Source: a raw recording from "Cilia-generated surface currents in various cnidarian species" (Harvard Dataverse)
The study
Live cnidarians of many groups (including corals, anemones, octocorals, hydrozoans and jellyfish) were filmed after a concentrated suspension of fluorescent beads was applied, to trace any water movement along the body surface. There are usually three specimens or colonies per species; no treatments or controls are recorded.

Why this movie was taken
It is one recording of this survey, one of three Pseudoplexaura colonies listed. Pseudoplexaura is a gorgonian octocoral, with branches bearing retractile eight-tentacled polyps. Beads are 63-75 µm and appear as bright dots, clumps or clouds, or as discs when out of focus; glow makes them look larger. Neither cilia nor tissue is recorded as stained. It is a single magnified colour-camera view under red fluorescence lighting; the round black border is the edge of the optics. 359 frames, 0.1668 s apart, cover 0.0 to 59.7 s of a 60 s video (one frame in 5 kept, 29.97 frames/s taken as real time). Scale, orientation and time of bead application are not recorded. Beads can also move by sinking, leftover flow or the animal's own movements, and can stick in mucus; whole-view shifts and focus or brightness changes can come from the camera or operator.

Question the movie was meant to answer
Do the beads move relative to the colony surface, and if so where, in what direction and how coherently?

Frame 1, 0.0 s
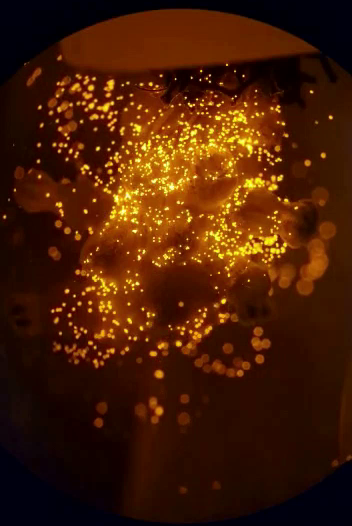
This is a piece of a *Pseudoplexaura* colony, a gorgonian whose polyps are joined by a shared fleshy tissue, the coenenchyme, stiffened by calcareous sclerites and crossed by canals linking the gut cavities. Each polyp can spread eight pinnate tentacles to feed or pull back into the coenenchyme. In octocorals generally, ciliated epithelium and secreted mucus cover the outer surface, and cilia also drive flow inside the gut and canals. How far the outer cilia move water is less clear, and the beads probe this: a working ciliary layer should carry neighbouring beads along shared paths, whereas mucus or weak flow would leave them stuck, sinking or drifting.

At the start the colony already carries a heavy bead load, densest across the central tissue and in patches along the margins of rounded lobes. These blunt lobes projecting from the sides are probably polyps or polyp mounds, some with dark ends; I cannot make out a crown of spread tentacles, so they may be partly or fully withdrawn. Clumped beads could be held by mucus or simply have settled in hollows. Larger, blurred discs beyond the tissue are beads at other depths, so not every bead reports surface flow. One frame cannot show transport.

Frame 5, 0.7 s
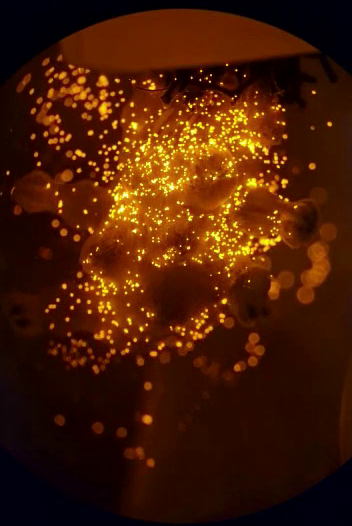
The colony holds still while the water around it carries loose beads away, most probably on flow left over from application, with some sinking. The polyp and lobe outlines barely change, and most bead clusters on the central coenenchyme keep their arrangement, so over these 0.7 s the tissue shows neither a contraction nor obvious ciliary sweeping. Mucus, hollows or slow near-surface water could all hold those beads.

Beside the colony, the loose cloud on the left drifts steadily outward as a group, and beads by the opposite margin shift slightly the other way. Beads beyond the lower lobes travel much faster, away from the colony, and several leave view or focus. Coherence alone therefore does not identify cilia: the quickest motion is in open water, away from the epithelium, where a ciliary current should weaken. A slower ciliary current along the tissue could still emerge once this drift subsides.

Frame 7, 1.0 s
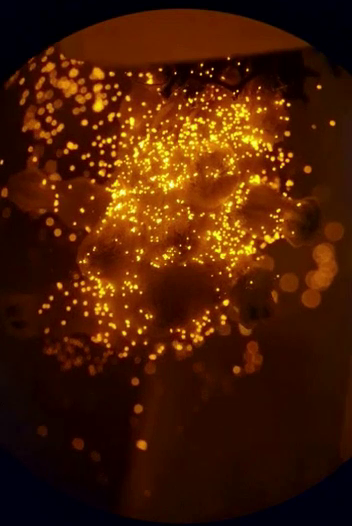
Little in the colony itself changed; most of the new apparent movement here is optical. Polyp lobes, the mounting edge and beads on the coenenchyme all spread slightly outward from the middle together, which starts only at 1.0 s and is a magnification change, not growth. Bead clusters on the central tissue keep their arrangement, so this is not evidence of polyp expansion or of an epithelium sweeping particles aside. The view had been steady until then, so the left cloud's earlier outward drift was real motion of water or sinking beads.

That cloud also blurs progressively while tissue beside it stays sharp, so its beads are probably leaving the plane of focus, as beads settling along the line of sight would. In the open water beyond the lower lobes, separate beads keep streaming away from the colony several times farther than the shared expansion explains. Residual flow or sinking fits best. The beads held against the tissue show no resolvable ciliary transport, but 0.3 s would miss a slow current.

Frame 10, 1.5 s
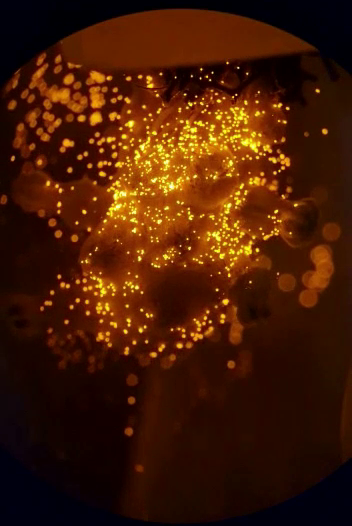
The colony stays quiet and keeps its beads, while loose beads in the surrounding water are still carried around. Polyp lobes shift slightly inward together, the reverse of the earlier shared spreading, so this is the magnification settling back and not contraction. Beads on the coenenchyme move with the tissue and keep their neighbours over this half second, still consistent with mucus, resting in hollows, or flow too slow to resolve.

Beside the colony, outer beads of the left cloud continue outward and clumps rearrange against the tissue despite that inward shift, so water or beads there are really moving. The cloud keeps losing focus while the tissue does not, which suggests that its beads are also changing depth. Two or three beads off the opposite margin drift toward the colony and along it, farther than the tissue shifts.

Below the lobes, a chain of beads keeps streaming away and others leave view; the unevenness of its steps comes at least partly from the changing magnification. Differing directions in open water fit leftover circulation plus sinking better than one ciliary current.

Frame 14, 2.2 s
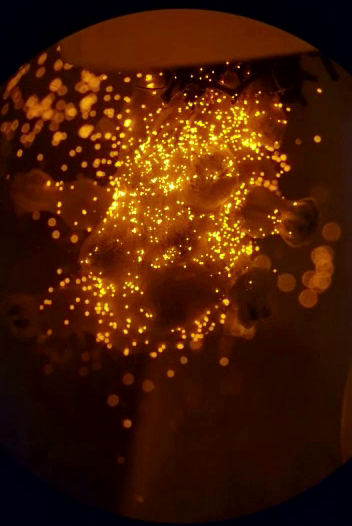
The colony stays still while water just beyond it is clearly moving. Polyp lobes and beads on the middle of the coenenchyme hold position, yet the blurred clumps slide steadily outward, farthest in the outer cloud and least beside the tissue. Drag from a solid surface would slow water this way, although the blur means depth differs too.

The bead load is not held equally everywhere. Along the colony's flanks and lower margin most beads already edge outward by a fraction of a bead width, neighbours in step, which is too little over 0.7 s to say what moves them.

Just above the left lobe, one bead travels toward the colony and another passes along it, against the cloud. Beads off the opposite margin also approach. Below, beads continue leaving the lower margin, now in even steps. Leftover circulation, with some sinking, probably explains these layered, opposing paths in the water; a slow transport along the tissue may be starting to show.

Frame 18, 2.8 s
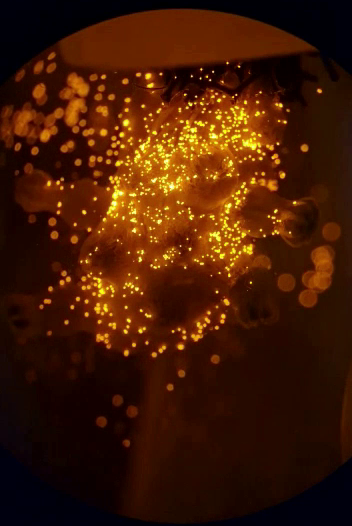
The colony stays quiet, but part of its bead load is now creeping across the tissue while water shears past. Bead clusters on the central coenenchyme keep their arrangement, and I see no clear polyp contraction or expansion. Toward the flanks, by contrast, neighbouring beads shift outward together: those on the right flank toward that edge, those on the lower lobe outward and down. Paths shared with neighbours on otherwise still tissue could be ciliary or mucus transport, or beads rolling down a convex surface.

In the left cloud, blurred outer clumps slide farther outward, whereas the sharper beads nearest the tissue barely shift. One bright clump also dims as it moves, probably changing depth.

Below the lobes, several beads travel away and sideways at different speeds, but one beneath the lower right lobe moves almost purely sideways. On the right, a bead continues toward the colony. Sinking alone cannot produce such mixed directions, so leftover circulation probably contributes in the water. The large discs beside the right lobe stay fixed, suggesting they rest on or adhere to an out-of-focus surface.

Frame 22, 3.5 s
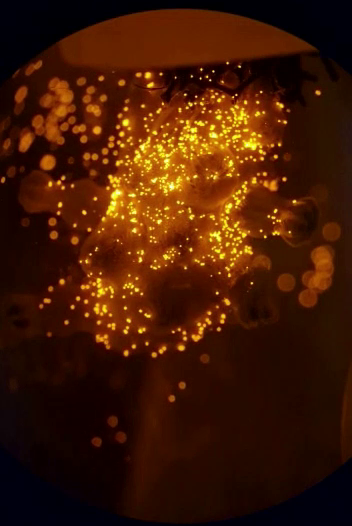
The left lobe makes a small withdrawal, which suggests a living polyp using its muscles. Its tip pulls in by about a bead width at about 3.5 s while its base stays put and its outline remains sharp, so blur alone does not explain it. The step is only about a twentieth of the lobe's length.

Beads on the flanks of the coenenchyme continue to creep outward in step with their neighbours, while those in the middle hold. Beads along the seam between the left lobe and the colony bunch into a brighter strip, fed from the tissue beside it.

In the left cloud, outer clumps again slide outward several times farther than beads beside the tissue. Just above the left lobe, a faint bead or clump brightens abruptly near 3.3 s as it moves outward and toward the lobe; it probably changed depth or came out from behind others. A bead passes outward along the lobe while another enters from beyond its tip, moving inward, so paths oppose even close together. The right-hand bead keeps approaching the colony, then dims. Below, three grouped beads descend about twice as fast as a nearer pair, while another still moves sideways.

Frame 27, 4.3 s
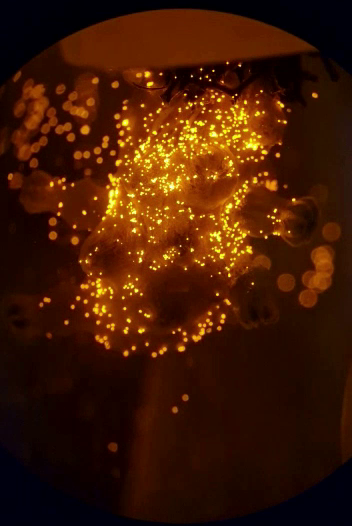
The colony sheds beads across its surface: over the last 3 s about a third of the beads on the visible tissue have moved, nearly all outward toward the nearest margin. Those on the left go left, those on the right go right, those on the lower lobe go down, and a few near the mount creep toward it, while the middle holds. Neighbours share direction, at roughly one bead width every three seconds. One passing water current, or sinking in one direction across the view, would not drive all flanks apart. Cilia or sliding mucus could, and so could beads settling down a dome-shaped colony seen from above.

The left lobe keeps the slight shortening it made at 3.5 s, supporting a small polyp withdrawal.

A bead passing that lobe shows that some moving water lies behind the colony. The large, blurred bead above it moves outward and down, is cut off by the lobe's edge from about 3.7 s, then partly reappears beyond its tip by 4.3 s. The outer cloud, similarly blurred, moves about three times as far as sharper beads nearer the tissue and may also lie behind, so its speed may reflect depth more than drag. Below, the paired beads keep descending slowly; one of the faster trio remains visible, and the sideways bead fades out.

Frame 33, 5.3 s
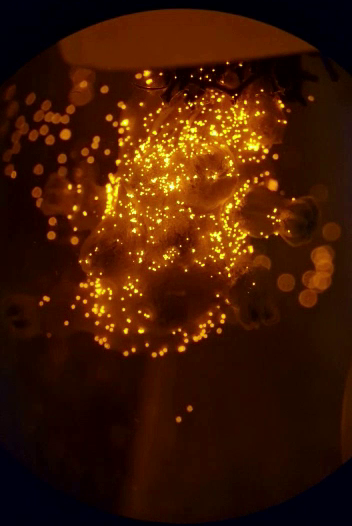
The left lobe abruptly contracts, which makes it very probably a polyp. It stays extended until about 5.0 s, begins to shorten by 5.2 s, and by 5.3 s its blunt end has pulled well in toward the colony while its base holds. Such speed fits muscle: in octocorals, longitudinal retractor muscles along the mesenteries shorten the polyp, displacing gut fluid. Contact with beads may have triggered it, but spontaneous withdrawal is equally possible.

Beads on the polyp ride inward with it, so they are held to its tissue, perhaps by mucus, and their movement is not ciliary transport. The two beads just below stay put, so they are not on the moving part. Beads newly uncovered past the retracted end support water lying behind the colony.

The right lobe and central bead clusters do not respond, so the contraction is local so far. The left cloud continues outward and downward, beginning before the contraction and thus not caused by it.

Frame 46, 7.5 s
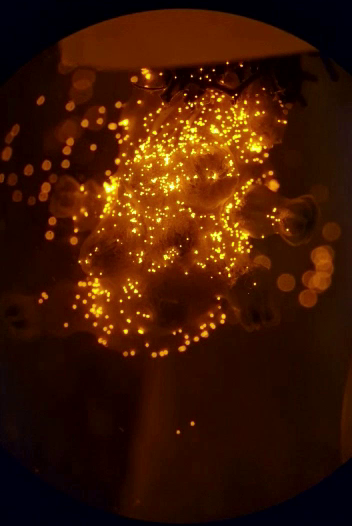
The left polyp finishes its withdrawal and then stays down. Most of the shortening is over by about 6.0 s; its rounded end then creeps inward and settles, with no re-extension by 7.5 s. A fast pull followed by a hold suggests sustained retractor-muscle tension, probably with gut fluid already displaced into the colony's canals. Beads on the polyp move farther toward its base than the end does, so the narrow stalk-like part probably shortens more than the rounded end.

The bead strip at that base is a different matter. It was already thickening before the contraction, and beads from the neighbouring coenenchyme keep moving outward to it and then along it into the angle above the polyp. Folding may tighten it, but a real stream of beads along the tissue supplies it. The other flanks also keep shedding beads outward at an undiminished pace, while central beads keep their neighbours.

The loose cloud keeps an almost steady outward and downward course, so the contraction does not pump the surrounding water noticeably. Near 6.8 s two beads emerge from the polyp's upper outer edge, again placing that flow behind the colony. The right polyp makes no abrupt response. The pair below continues descending slowly, as sinking would produce.

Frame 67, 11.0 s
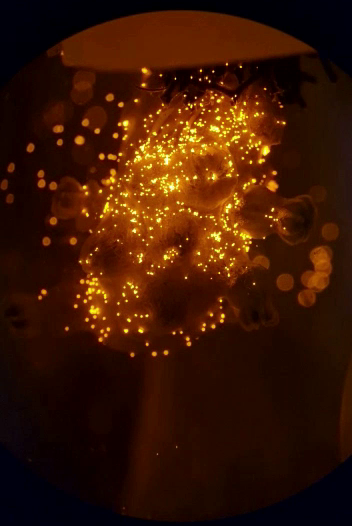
The colony keeps moving beads across its surface and off its edge, most plainly in the angle beside the left polyp's base. The clump gathered there, supplied along the bead strip, separates from the strip below by about 9.3 s, then breaks up after about 10.0 s, leaving a few scattered beads. The clump was therefore loose, probably now sliding over the colony's edge. The beads feeding it follow neighbouring paths along the tissue, as cilia or a moving mucus sheet would produce, though settling down the curved surface remains possible.

The left polyp stays withdrawn, keeping its shortened outline for another 3.5 s, so it is still probably held by muscle tension. Just above, two beads leave the colony margin and travel almost straight outward, speeding up as they go, while the outer cloud keeps moving outward and down. Other beads emerge past the polyp's upper edge from about 8.7 s, again fitting flow behind it. Most central beads keep their neighbours. The lower pair now drifts sideways nearly as far as it descends, so it is not simply sinking, as I suggested.

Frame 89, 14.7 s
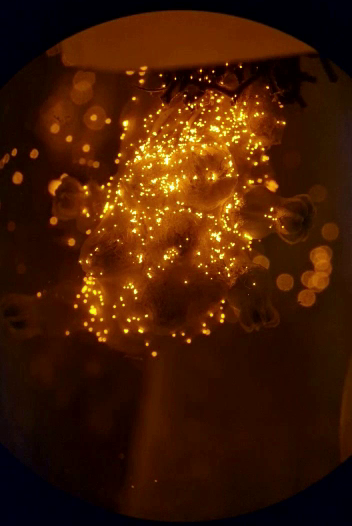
The left polyp stays withdrawn and still while a mass of beads leaves the colony and is carried past it, probably behind it. From about 11.7 s a blurred, bright clump shows at the tissue edge above the polyp's base, just where the sharp clump broke up a second earlier; it is probably that same material, now over the edge and deeper. It barely moves until 12.8 s, then speeds outward, and by 14.7 s it shows beyond the polyp's far upper side, cut off by the polyp's outline. That clear clipping strengthens the earlier case for outward flow behind the colony. Acceleration away from the tissue suggests a mucus-bound or crowded mass escaping slow water near the surface into faster flow.

The outer cloud keeps its outward and downward course, as do smaller beads newly leaving the upper margin. At the lower margin, two beads disappear one after the other, so some load is being lost there too. On the visible tissue, beads still creep outward to the flanks in step with their neighbours, while most central beads stay put; this supply to the edges explains why losses continue. The right polyp makes no sudden movement but has drawn in very slightly.

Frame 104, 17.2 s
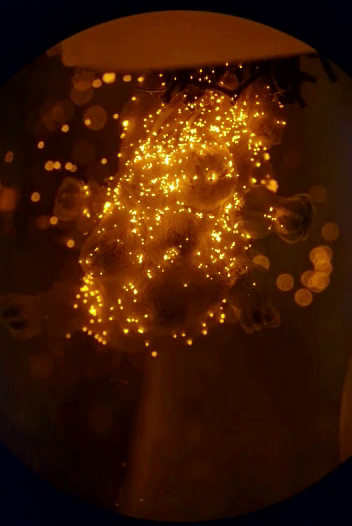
The left polyp stays withdrawn while the mass of beads that escaped from behind it is carried off into open water. By 15.0 s the mass has cleared the polyp's outer edge, and by about 15.5 s it starts to split. A large, increasingly blurred part runs almost straight outward and slows after about 16.0 s, while a few smaller beads trail lower and fade. Loosely mucus-bound beads being pulled apart could explain this, but so could separate clumps at different depths.

The upper margin is also losing beads. Several move outward and slightly down in a loose file beside the mount, bunching into a bright group as they overtake or overlap. The pair of beads far below also drifts toward the same side while descending, so open water shares a broad flow with some sinking.

That flow does not account for the tissue itself. There the remaining loose beads still creep toward whichever margin is nearest, including the right-hand one, against the drift in the water. So the surface carries its own slow outward transport, by cilia, mucus or settling down its slope, while most central beads keep their neighbours. The right polyp does not respond abruptly.

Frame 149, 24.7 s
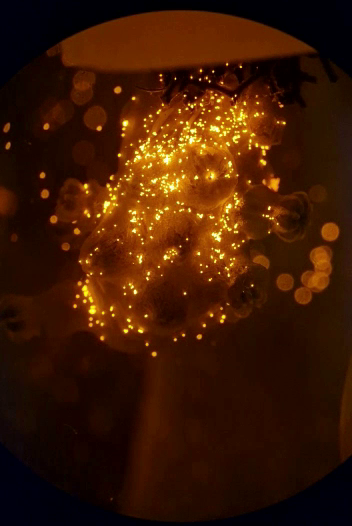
A second polyp, at the lower right, now withdraws. It stays extended until about 21.3 s, apart from a slight draw-in near 19.5 s, and within about half a second its dark, scalloped end has pulled in against the colony, where it remains at 24.7 s. This resembles the left polyp's pull-and-hold, so the retractor muscles are probably responsible again. The left polyp stays down. The right polyp shows no sudden pull but creeps inward, by about one bead width since 10.5 s. With about 16 s between the two contractions, separate local triggers seem likelier than one fast colony-wide signal.

Beads leaving the upper left margin follow one another along nearly the same outward, slightly downward path, speeding up away from the tissue. A later bead covers the same stretch about as fast as one about 4 s earlier, so this flow is not visibly decaying. That weakens my leftover-circulation explanation.

On the tissue, fewer beads now move, about one in six, but almost all still go outward, and at the same pace as earlier. The supply of loose beads is running down while whatever moves them keeps working, as cilia, slipping mucus or gravity on a slope would.

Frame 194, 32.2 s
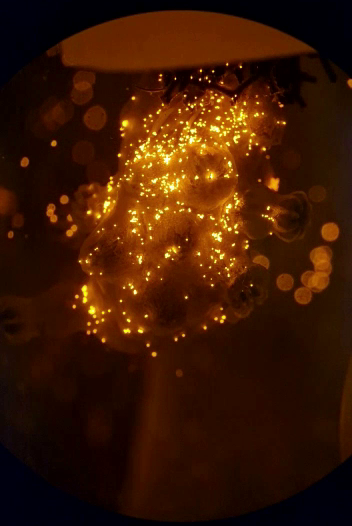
The left polyp contracts a second time, so its earlier hold was only partial withdrawal. The pull begins at about 25.5 s and is largely done within half a second, with slower shortening to about 27 s; its end draws further toward the colony, then holds while attached beads crowd near its base. Renewed retractor-muscle shortening is likely. The lower-right polyp stays down, and the right one only continues its slow creep inward, leaving the trigger unclear.

Beads just beyond the left polyp barely move as it withdraws, so they are not fixed to its tip. One is cut off by the polyp's outline and others come into view as it shortens, so they lie behind it, held on another surface, by mucus, or on tissue out of focus. By 32.2 s four are there; the lowest creeps slowly outward while the other three hold or nearly so. Further beads uncovered behind the polyp move outward and down toward them.

Farther out, beads from the upper margin travel outward, then curve increasingly downward, and a more blurred bead overtakes a sharper one. Another bead leaves the lower margin along a similar diagonal. These broad, curving paths suggest circulation combined with sinking in the water. The right margin also loses beads near 29 s, and the few loose beads left on the tissue still creep outward, while most central beads keep their neighbours.

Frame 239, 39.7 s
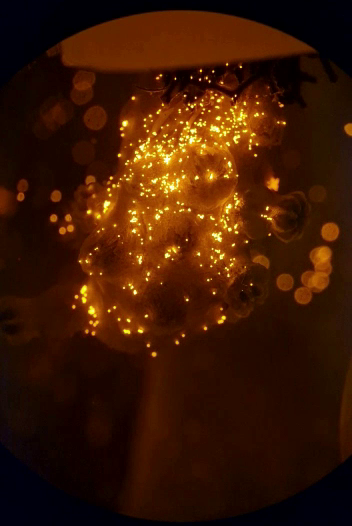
The polyps make no sudden movement. The left one keeps its fully shortened outline and the lower-right one remains withdrawn, while the right one continues to shorten slowly.

Just beyond the left polyp, a group of beads drifts outward past the four that were already there. Around 34.7 s one passing bead overlaps the outermost fixed bead, then separates and goes on outward and down until it fades, so none is captured. The outermost fixed bead and two others hold their places throughout, with passing beads beside or over them in the view, so slack water is unlikely; they probably rest on mucus, an out-of-focus part of the animal, or a nearby solid surface. The lowest of the four is not quite fixed: it creeps outward away from its neighbour by about two bead widths, about as slowly as loose beads on the tissue, as if carried along a surface.

Farther out, a single bead follows a steady diagonal, more downward than outward, and fresh beads appear above the polyp from 38.4 s. On the opposite side, a bead enters moving inward and down. Outward on the left and inward on the right are the same overall direction, so the open water may carry one broad current. On the visible tissue only about one bead in fourteen still moves, nearly all outward.

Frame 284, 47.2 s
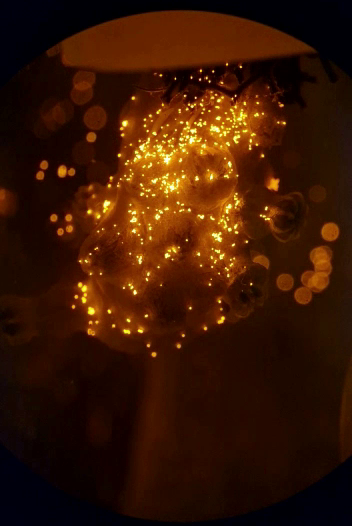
The colony's polyps make no clear contraction, yet the water carrying beads from behind the left polyp now appears to run faster. Two beads that emerge by 42.2 s start slowly, then accelerate outward and slightly down. A pair visible at 44.7 s and a bright clump at 46.0 s follow slightly higher, flatter paths, and the clump covers a similar stretch near the polyp at about twice the earlier pair's speed. Differing height or depth could account for this, but leftover flow should be fading by now. A sustained source is therefore likely: perhaps convection, or cilia on the hidden side. Sinking adds little to these flatter paths.

Of the four beads beyond the polyp, three hold their pattern as others pass above, and the lowest creeps only slightly outward, so all are probably in contact with some surface. Across the colony, a blurred bead travels inward and down below the right polyp, then fades.

On the visible tissue few loose beads remain. About fifteen still move, nearly all toward the nearest margin and no slower than earlier ones, most clearly across the lower lobe, where single beads cross bare tissue between stationary ones. That is transport along the surface, though now sparse; most central beads keep their neighbours.

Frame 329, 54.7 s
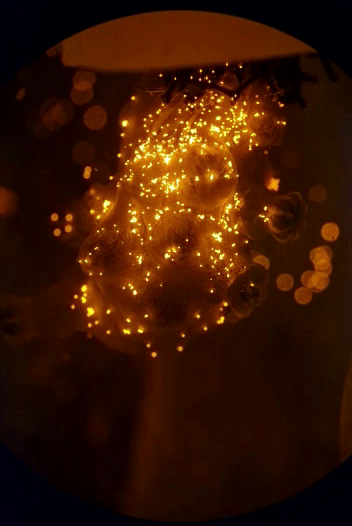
The left polyp pulls in once more, at about 54.0–54.3 s, a smaller sharp step than its earlier two large contractions, with beads on it riding inward. Renewed retractor-muscle shortening fits, and it shows that the polyp still had length to lose after half a minute of holding. The right polyp continues its slow shortening.

The open water flowing past the colony looks increasingly like one broad cross-current with a downward component. The earlier group leaves view by 51.0 s, with its highest bead fastest; after a gap, two more beads emerge above the left polyp from about 53.4 s, shortly before its contraction. A bead from the lower-right margin meanwhile descends steadily while drifting beneath the colony toward the left polyp's side. Cilia on the hidden side could release beads in bursts, but intermittent supply can also explain the gap.

Of the four beads beyond the left polyp, three hold while the lowest creeps outward, so it may be loosely held, perhaps by mucus. On the visible tissue only about fifteen beads shift, and they no longer share a clear outward direction, so surface transport is not resolved in this interval; too few loose beads may remain to show it.

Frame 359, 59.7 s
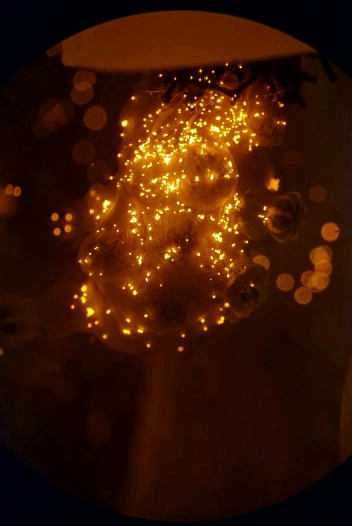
The outside flow persists to the end, and a pair of beads past the left polyp now reveals its shear. They travel together, turning from upright to nearly side by side as the upper bead moves ahead outward, then separate slightly. Water is therefore probably moving outward faster above than below. The pair speeds up until about 57 s, then levels off while its path bends steadily downward. Beads this small reach a constant sinking speed almost at once, so the bend implies that the water itself turns downward. Convection or a circulation roll fits, though hidden cilia cannot be excluded.

The four beads beyond the polyp no longer creep, so all are probably held. The left polyp stays down without a further step, and the right one still shortens very slowly. Beads still leave the lower margin, but on the rest of the visible tissue almost none move now. Most central beads have kept their neighbours for a minute, so they are probably stuck in mucus or hollows, and with the loose beads gone the surface has little left to reveal whatever carried them outward.

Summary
The colony's polyps share one fleshy tissue, and each can withdraw by muscle. In this movie they behaved largely separately while the tissue shed loose beads outward and water moved past it. Many beads left during the first seconds, especially from the lower margin, and losses continued more slowly. Most central beads kept their neighbours, probably through mucus or hollows.

The left polyp made a small withdrawal at about 3.5 s, contracted strongly at 5.0–6.0 s, shortened again at 25.5–27 s and once more, slightly, at 54.0–54.3 s. The lower-right polyp withdrew within about half a second at 21.3–21.9 s. The right polyp made no sudden pull but shortened steadily, by more than two bead widths between 10.5 s and the end.

From about 6.8 s beads, and from 11.7 s a clump, emerged from behind the left polyp and moved outward, often accelerating and later curving downward. This suggests sustained circulation with sinking, though hidden cilia remain possible.

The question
Yes: beads move relative to the colony surface, and coherently. On the visible tissue about a third of the beads moved between 1.5 and 4.3 s, 95% of them outward toward the nearest margin: left on the left flank, right on the right, down on the lower lobe, and a few toward the mount. Neighbours shared direction, at roughly one bead width every three to four seconds, or about 20 µm/s if the closest beads are touching. By 17–25 s about one in six moved, and by 40–47 s about one in twenty, still mostly outward and at nearly the same speed; after that no common direction could be resolved. The middle of the tissue stayed still. In open water beads moved several to many times faster, outward beside the left polyp and, later, toward the same side beneath the colony.

Because the flanks diverge, one water current cannot explain the surface motion, and its steady pace argues against fading leftover flow. Cilia or a slipping mucus sheet would fit. So would beads settling down a dome-shaped colony seen from above; the blurring of the early cloud is consistent with sinking along the line of sight. Orientation and application time are unknown and there is no inert control, so ciliary driving is neither shown nor excluded.

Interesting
First, the outward shedding kept its speed while the number of moving beads fell, as if a constant drive were emptying a limited supply. This would clean the tissue and gather particles at its edges, as in the clump that built up beside the left polyp's base and broke away after about 10 s. I am confident of the motion, not of its cause. Filming a killed or cilia-inhibited colony in the same position, and tilting the colony, would separate cilia from gravity.

Second, polyps withdrew at separate times, and the left did so in steps. Local triggers, such as bead contact, could act without rapid colony-wide conduction. I am confident of the contractions, less of independence. Touching single polyps with or without beads, while recording neighbours, would test this. Meanwhile the far lower-left polyp's end shifted outward by over a bead width, mostly between 10.5 and 32 s, as the right polyp shortened; it may be extending, perhaps as gut fluid is redistributed, or only leaning. Tracer in the canals could test it.

Third, four beads lay nearly fixed beyond the left polyp, most of them uncovered as it shortened. Three held while the lowest crept outward until about 56 s, so they probably touched a surface, perhaps mucus or hidden tissue, and possibly one that carried beads too. Focal sectioning and mucus staining would show what it is.

